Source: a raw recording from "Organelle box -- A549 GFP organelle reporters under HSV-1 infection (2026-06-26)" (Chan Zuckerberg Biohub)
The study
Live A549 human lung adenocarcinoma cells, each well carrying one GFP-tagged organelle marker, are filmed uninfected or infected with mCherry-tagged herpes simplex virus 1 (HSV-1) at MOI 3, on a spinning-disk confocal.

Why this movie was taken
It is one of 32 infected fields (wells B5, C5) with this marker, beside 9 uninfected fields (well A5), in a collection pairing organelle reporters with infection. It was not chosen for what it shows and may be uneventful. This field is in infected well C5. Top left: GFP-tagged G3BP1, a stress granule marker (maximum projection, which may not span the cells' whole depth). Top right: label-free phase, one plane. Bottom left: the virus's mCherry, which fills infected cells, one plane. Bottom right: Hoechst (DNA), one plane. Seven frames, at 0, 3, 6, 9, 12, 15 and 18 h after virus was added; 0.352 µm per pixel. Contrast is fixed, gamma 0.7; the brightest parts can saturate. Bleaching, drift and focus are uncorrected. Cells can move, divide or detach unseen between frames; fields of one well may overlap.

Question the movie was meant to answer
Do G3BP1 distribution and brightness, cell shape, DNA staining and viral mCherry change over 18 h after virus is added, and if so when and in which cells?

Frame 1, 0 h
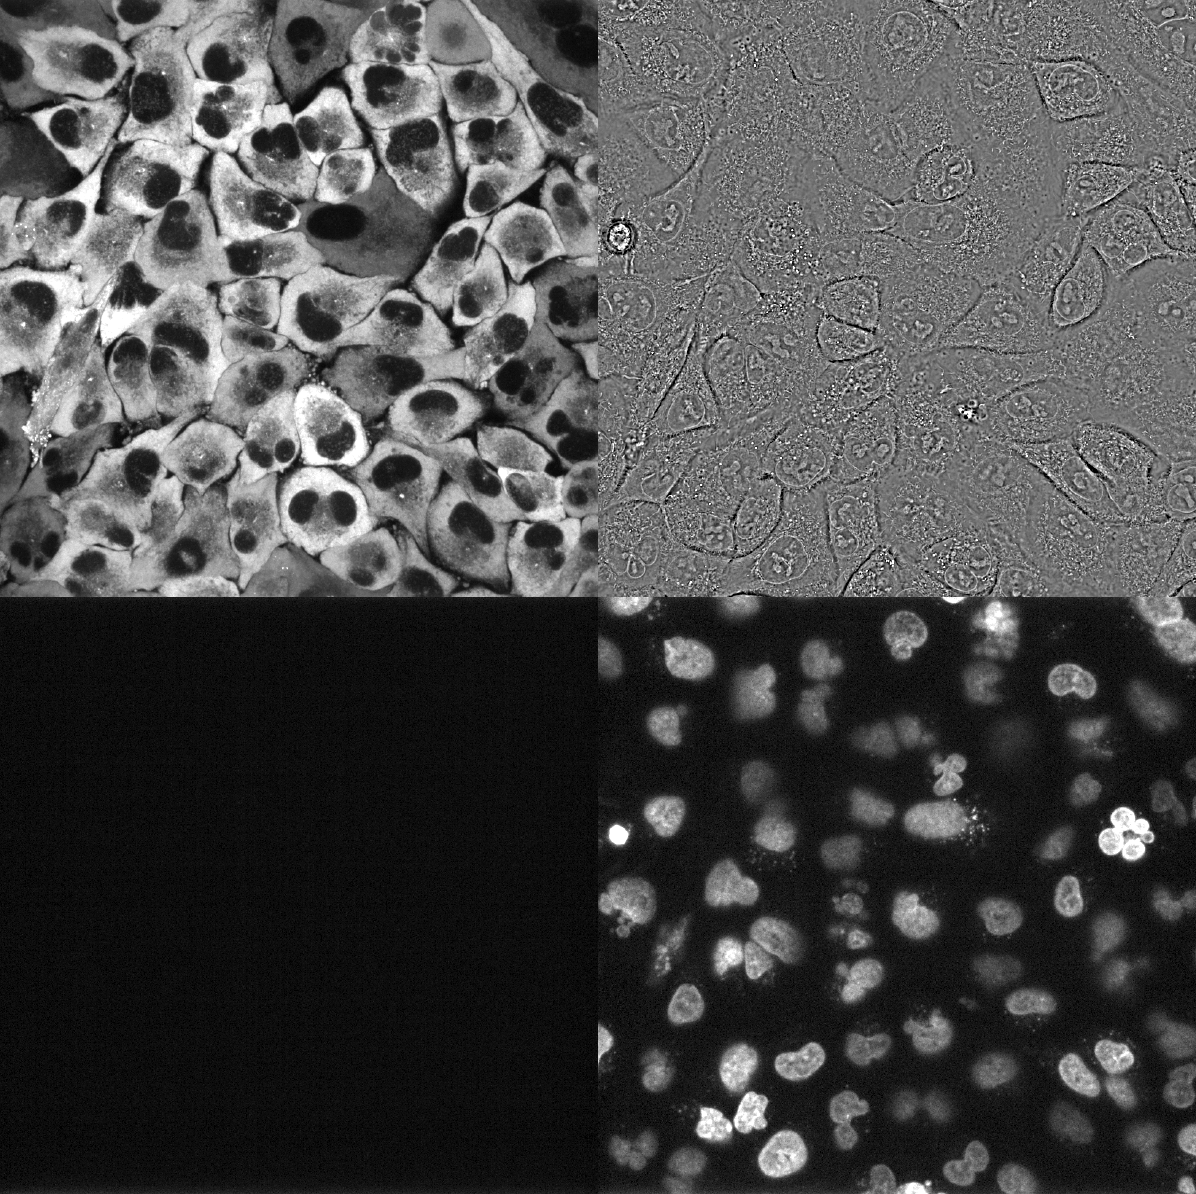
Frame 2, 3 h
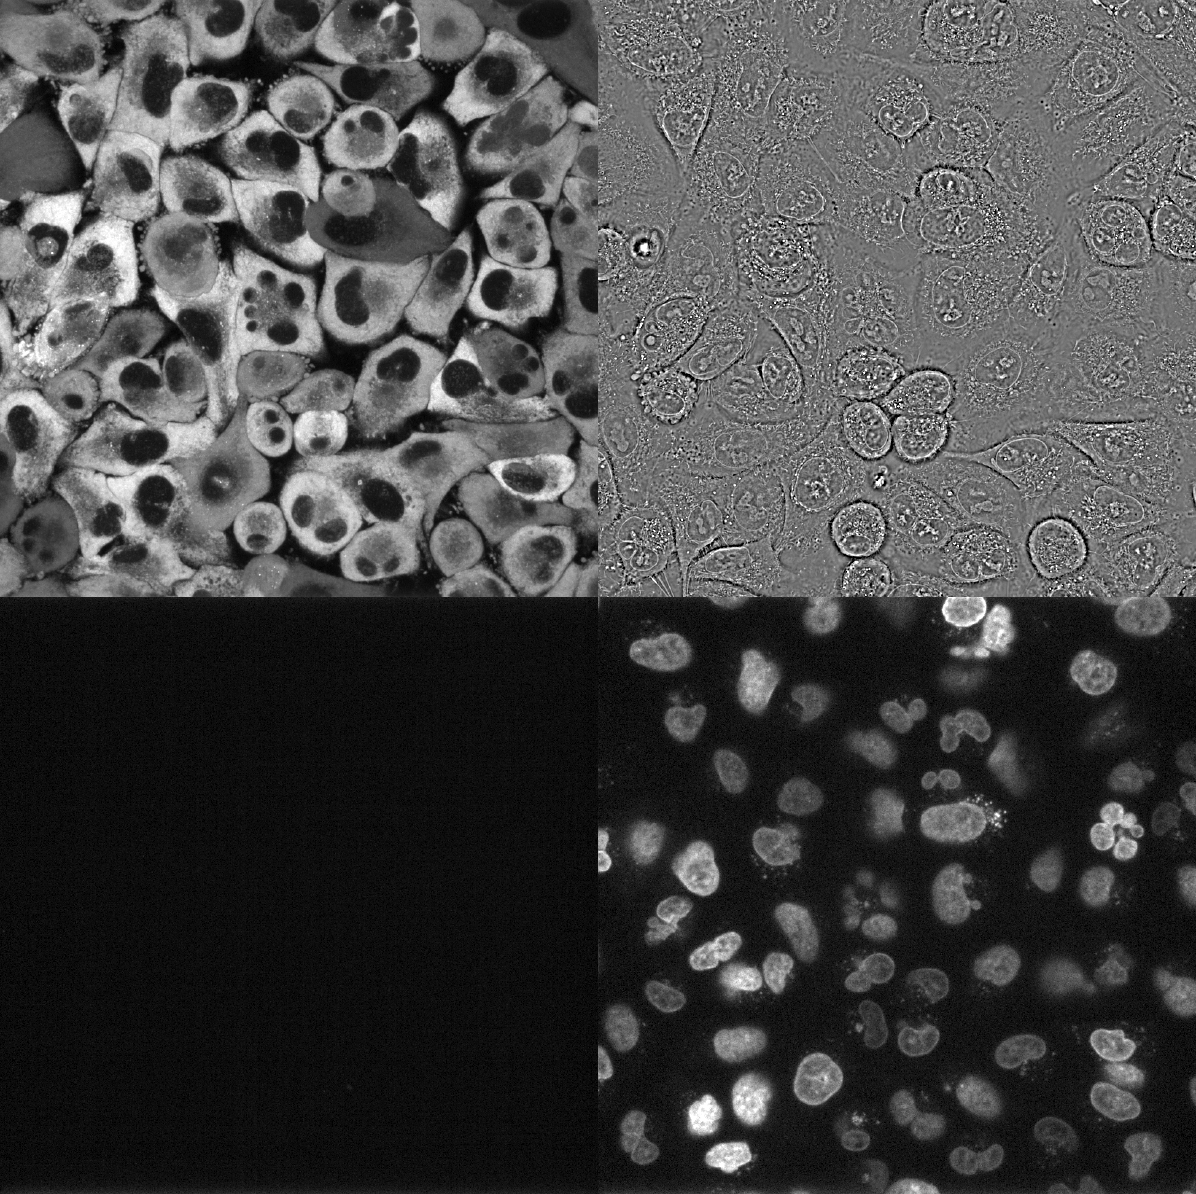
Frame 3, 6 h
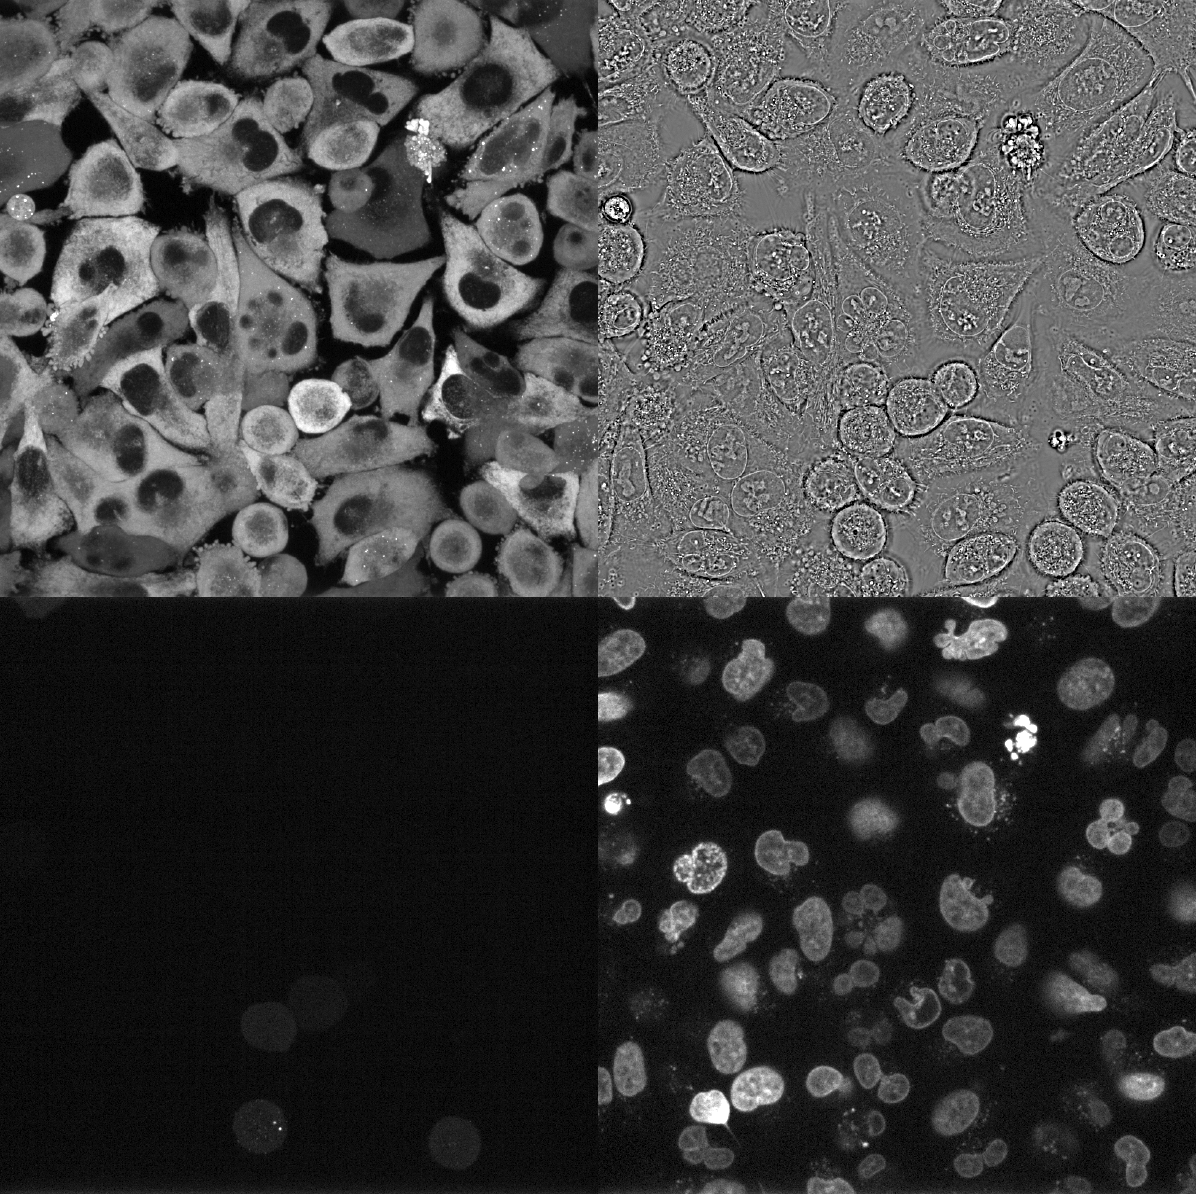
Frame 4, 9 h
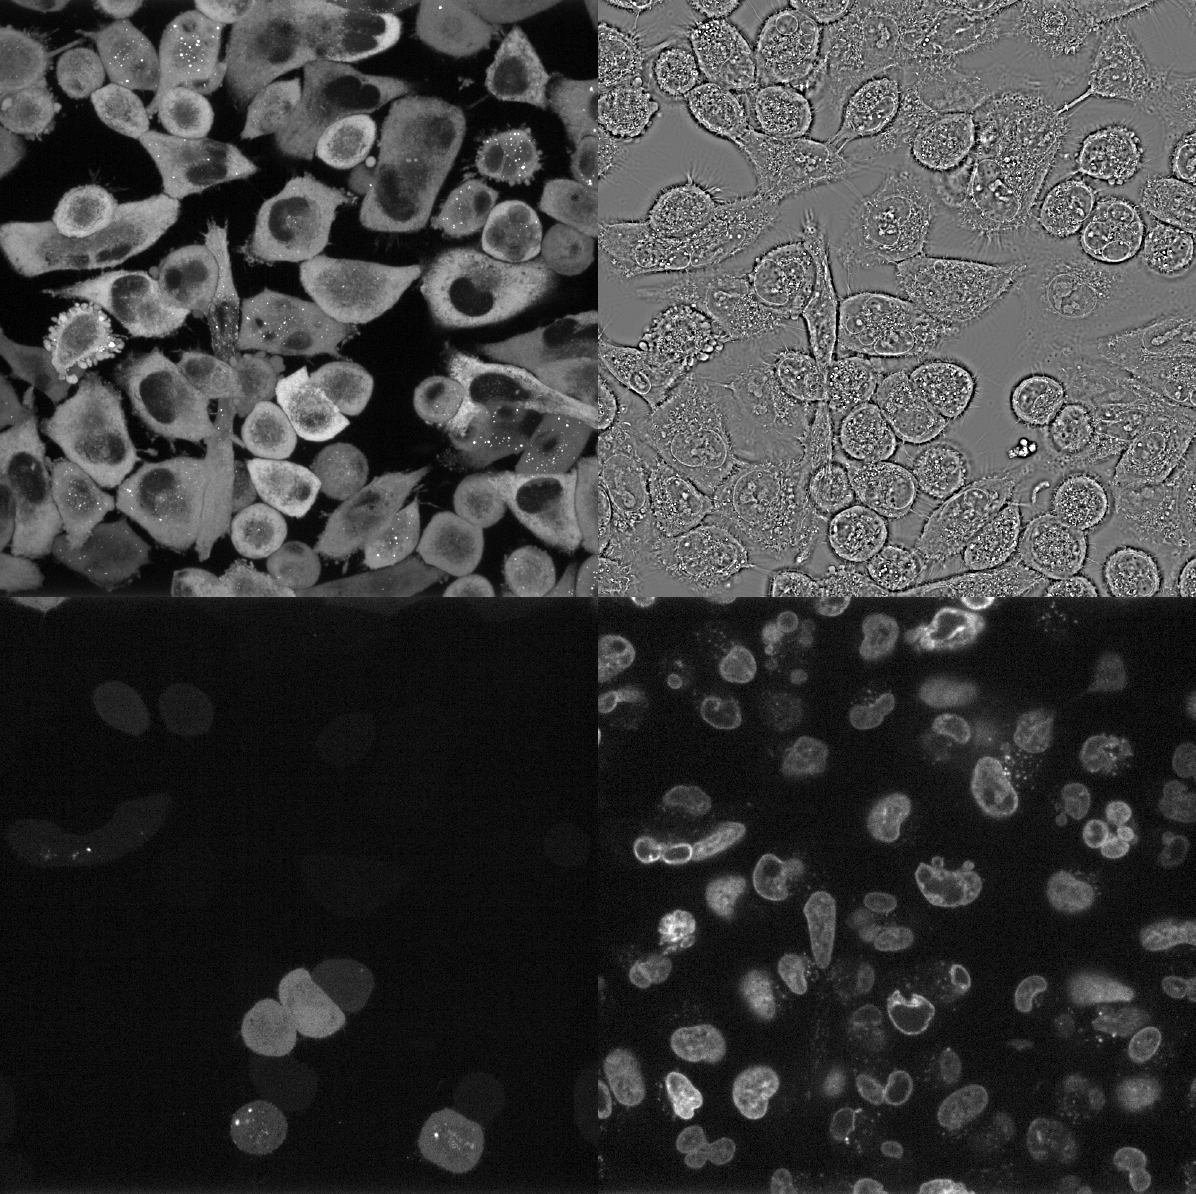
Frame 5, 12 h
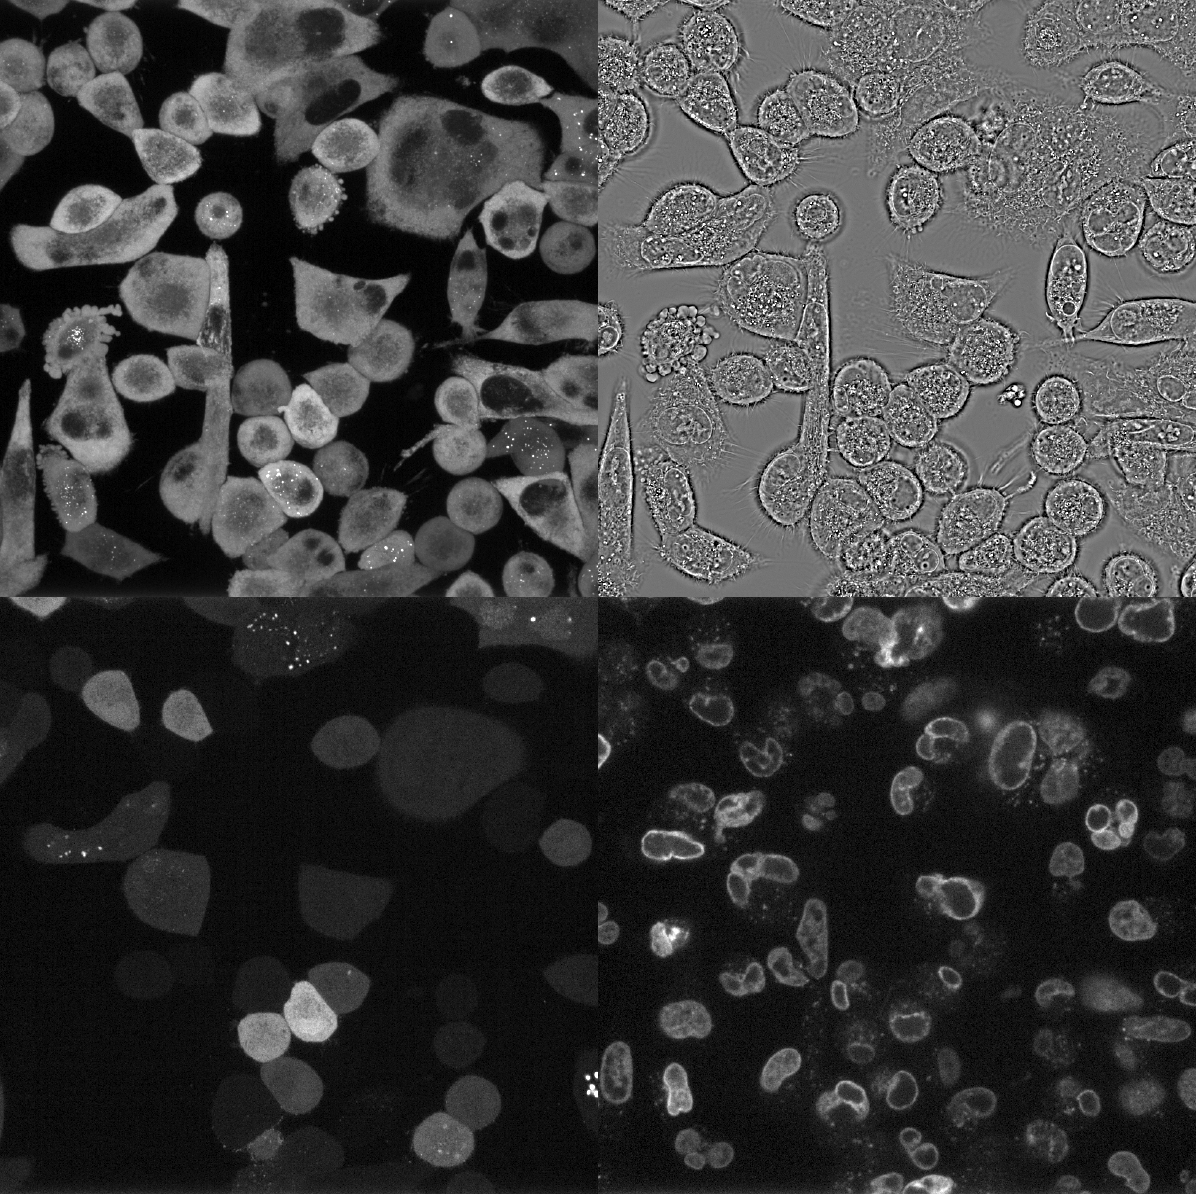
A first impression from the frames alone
The giant cell may begin as a G3BP1-poor cell that takes on a neighbour's body and then gains G3BP1. At 0 h a large cell with unusually low G3BP1 and one big oval nucleus lies here. At 3 and 6 h a small, round, G3BP1-brighter body overlies or sits inside it. At 9 h a larger cell at about the same place has two nuclei and looks intermediate in G3BP1, although the field is dimming. By 12 h it is giant, with three nuclei. Low-plus-bright giving intermediate is what cytoplasmic mixing by fusion would produce. Engulfment would keep the contents separate at first. The notes date the merger only to 9-12 h, so this would move its start before detectable mCherry. Identity across the three-hour gaps is inferred from position and the large oval nucleus.

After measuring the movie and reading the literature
Dim infected cell probably fused with a neighbour
In a herpes-infected sheet of lung cells, one large cell with little G3BP1 acquired a second nucleus and about 1.7 times the G3BP1 between 6 and 9 hours, probably by fusing with a brighter neighbour that could not be identified for certain; the small round body lying on it is unlikely to be the main source.

Two limits come first. The event is one cell, and the 6-9 h gap means its fusion was not seen; donor and cause are inferred.

A large G3BP1-poor cell most likely founds the giant cell. At 0, 3 and 6 h it holds 0.44-0.49 of the field's median cytoplasmic G3BP1, with one large nucleus and a cluster of Hoechst specks. The brighter round body on it is real, with its own nucleus and a sharp edge at 3 and 6 h, and the dim cell gains no G3BP1 while they overlap.

By 9 h a cell with the same nucleus and specks has a second nucleus and 0.92 of the field's G3BP1. Its median rose 1.7-fold while the field dimmed, and it has no internal boundary. Later readings are 0.85-0.89 for the whole cell but about 0.6 near the large nucleus.

The body is a poor main source. With its nucleus masked it is nearly as bright as the product, so concentration alone does not exclude it. But it would have to be almost the whole mixture, and it is much smaller than the dim cell; its GFP sum is far below the gain; and a round remnant remains at 9 h. A larger bright neighbour fits better. Pooling with the granular upper-right cell predicts about 0.28, as observed, but that rests on area in a maximum projection. A triangular cell at 9 h may be that neighbour, and neither nucleus matches its nuclear area. The donor stays open.

Unfused dim cells showed no comparable jump in 3 of 3 measured, though one uninfected cell rose by 30% over six hours. New multinucleate bodies appear at 9 h in 3 of 3 other infected movies. None was noticed in 2 of 2 uninfected movies, which do contain binucleate cells from the start. A third nucleus at 12 h may come from the punctate cell to the right, judged by position only.

On timing, a start before 12 h is supported, but not one at 3-6 h. Viral mCherry is at background at 6 h and about one grey level above at 9 h, so nothing shows fusion before viral gene expression.

HSV-1 syncytia are well known and strain dependent; PMC5962101 is the nearest paper opened. The record names no strain and has no paper. What remains new is a single founder followed by unequal G3BP1. Filming two differently labelled populations every five minutes, with fusion-deficient virus, would test the donor and cause.

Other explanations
1. The round body was the main donor (reader's version). My first argument, that no proportion could work, was too strong: with its nucleus masked the body is 0.293-0.305, or about 0.27 after dimming, close to the product's 0.266-0.297. But the body would have to be nearly all of the mixture, whereas its area is 1296 against 6205 px; treated as a sphere it is perhaps a third of the pooled volume at most (estimate), giving about 0.19. Its projected GFP sum, about 290 after dimming, is far below the roughly 1040 gained. Its nucleus looks too small, and a remnant persists. About 7%; a partial contribution is open.
2. Synthesis or infection-driven rise in one cell. Second nucleus unexplained; 3 of 3 unfused dim cells show no such jump, though one rose by 30%. About 5%.
3. Rounding or thickening. Area rose, but by less than the median; could add to the gain. About 5% as whole cause.
4. Different cell, or a bright cell covering the dim one in the maximum projection. Same large nucleus, specks and position, one outline in phase; the three-hour gap prevents exclusion. About 10%.
5. Nuclear splitting of the peanut-shaped 6 h nucleus. Does not explain GFP; areas rough. Under 5%.
6. Engulfment or overlap of the body at 3-6 h: possible, untested, separate from the GFP gain.

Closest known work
Nearest, opened at search passages: PMC5962101, HSV-1 syncytia scored at 12-18 h, including MOI 3; wild type rarely fuses, syncytial mutants and salubrinal-treated cells do. Same: multinucleate HSV-1-infected cells. Differs: fixed or flow endpoints in the passages read, mainly Vero cells, no founder followed.
PMC10675736 (opened): strain HB94 fuses strongly, HN19 little; Vero, 24 h.
PMC10892784 (opened): hyperfusogenic ANG gB, luciferase fusion assay, fusion-from-without.
PMC13556964 (opened): review of syncytium-forming HSV-1.
PMC3131258 (opened): fusogenic HF-derived virus, giant cells in culture and tumours.
PMC1779275 (not opened, abstract only): fusion-from-without.
Left as new: only that one founder was followed by its unequal G3BP1-GFP in A549; not found in the searches made, which cover open-access titles and abstracts.

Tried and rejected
- Body as main donor: disfavoured by volume, GFP sum and remnant; the strict concentration argument was withdrawn.
- Start at 3-6 h: rel 0.45 to 0.49, no gain.
- Kidney-nucleus neighbour at 3 h as early partner: gone at 6 h beside bright debris while the dim cell stayed dim; death is likelier.
- Donor identity by nuclear area: inconclusive, came out against a simple match.
- Point samples of control dim cells hit gaps and nuclei; replaced by rings, of which one control reading (1.47) includes a bright neighbour.
- Automatic nuclear segmentation merges nuclei from 9 h and failed on the body's nucleus.
- First ROI run failed on a mask error; a check used.
- Drift: Hoechst shift about 0.25 px for 6-9 h; phase-panel large shifts at 0-3 and 9-12 h are unreliable.
- Projection: the maximum projection does not sum depth, so GFP sums and area-weighted mixtures are rough; it could hide a covering cell, but a partial overlap would show an edge. Fluorescence was also resized and gamma-scaled; only a small part saturates.

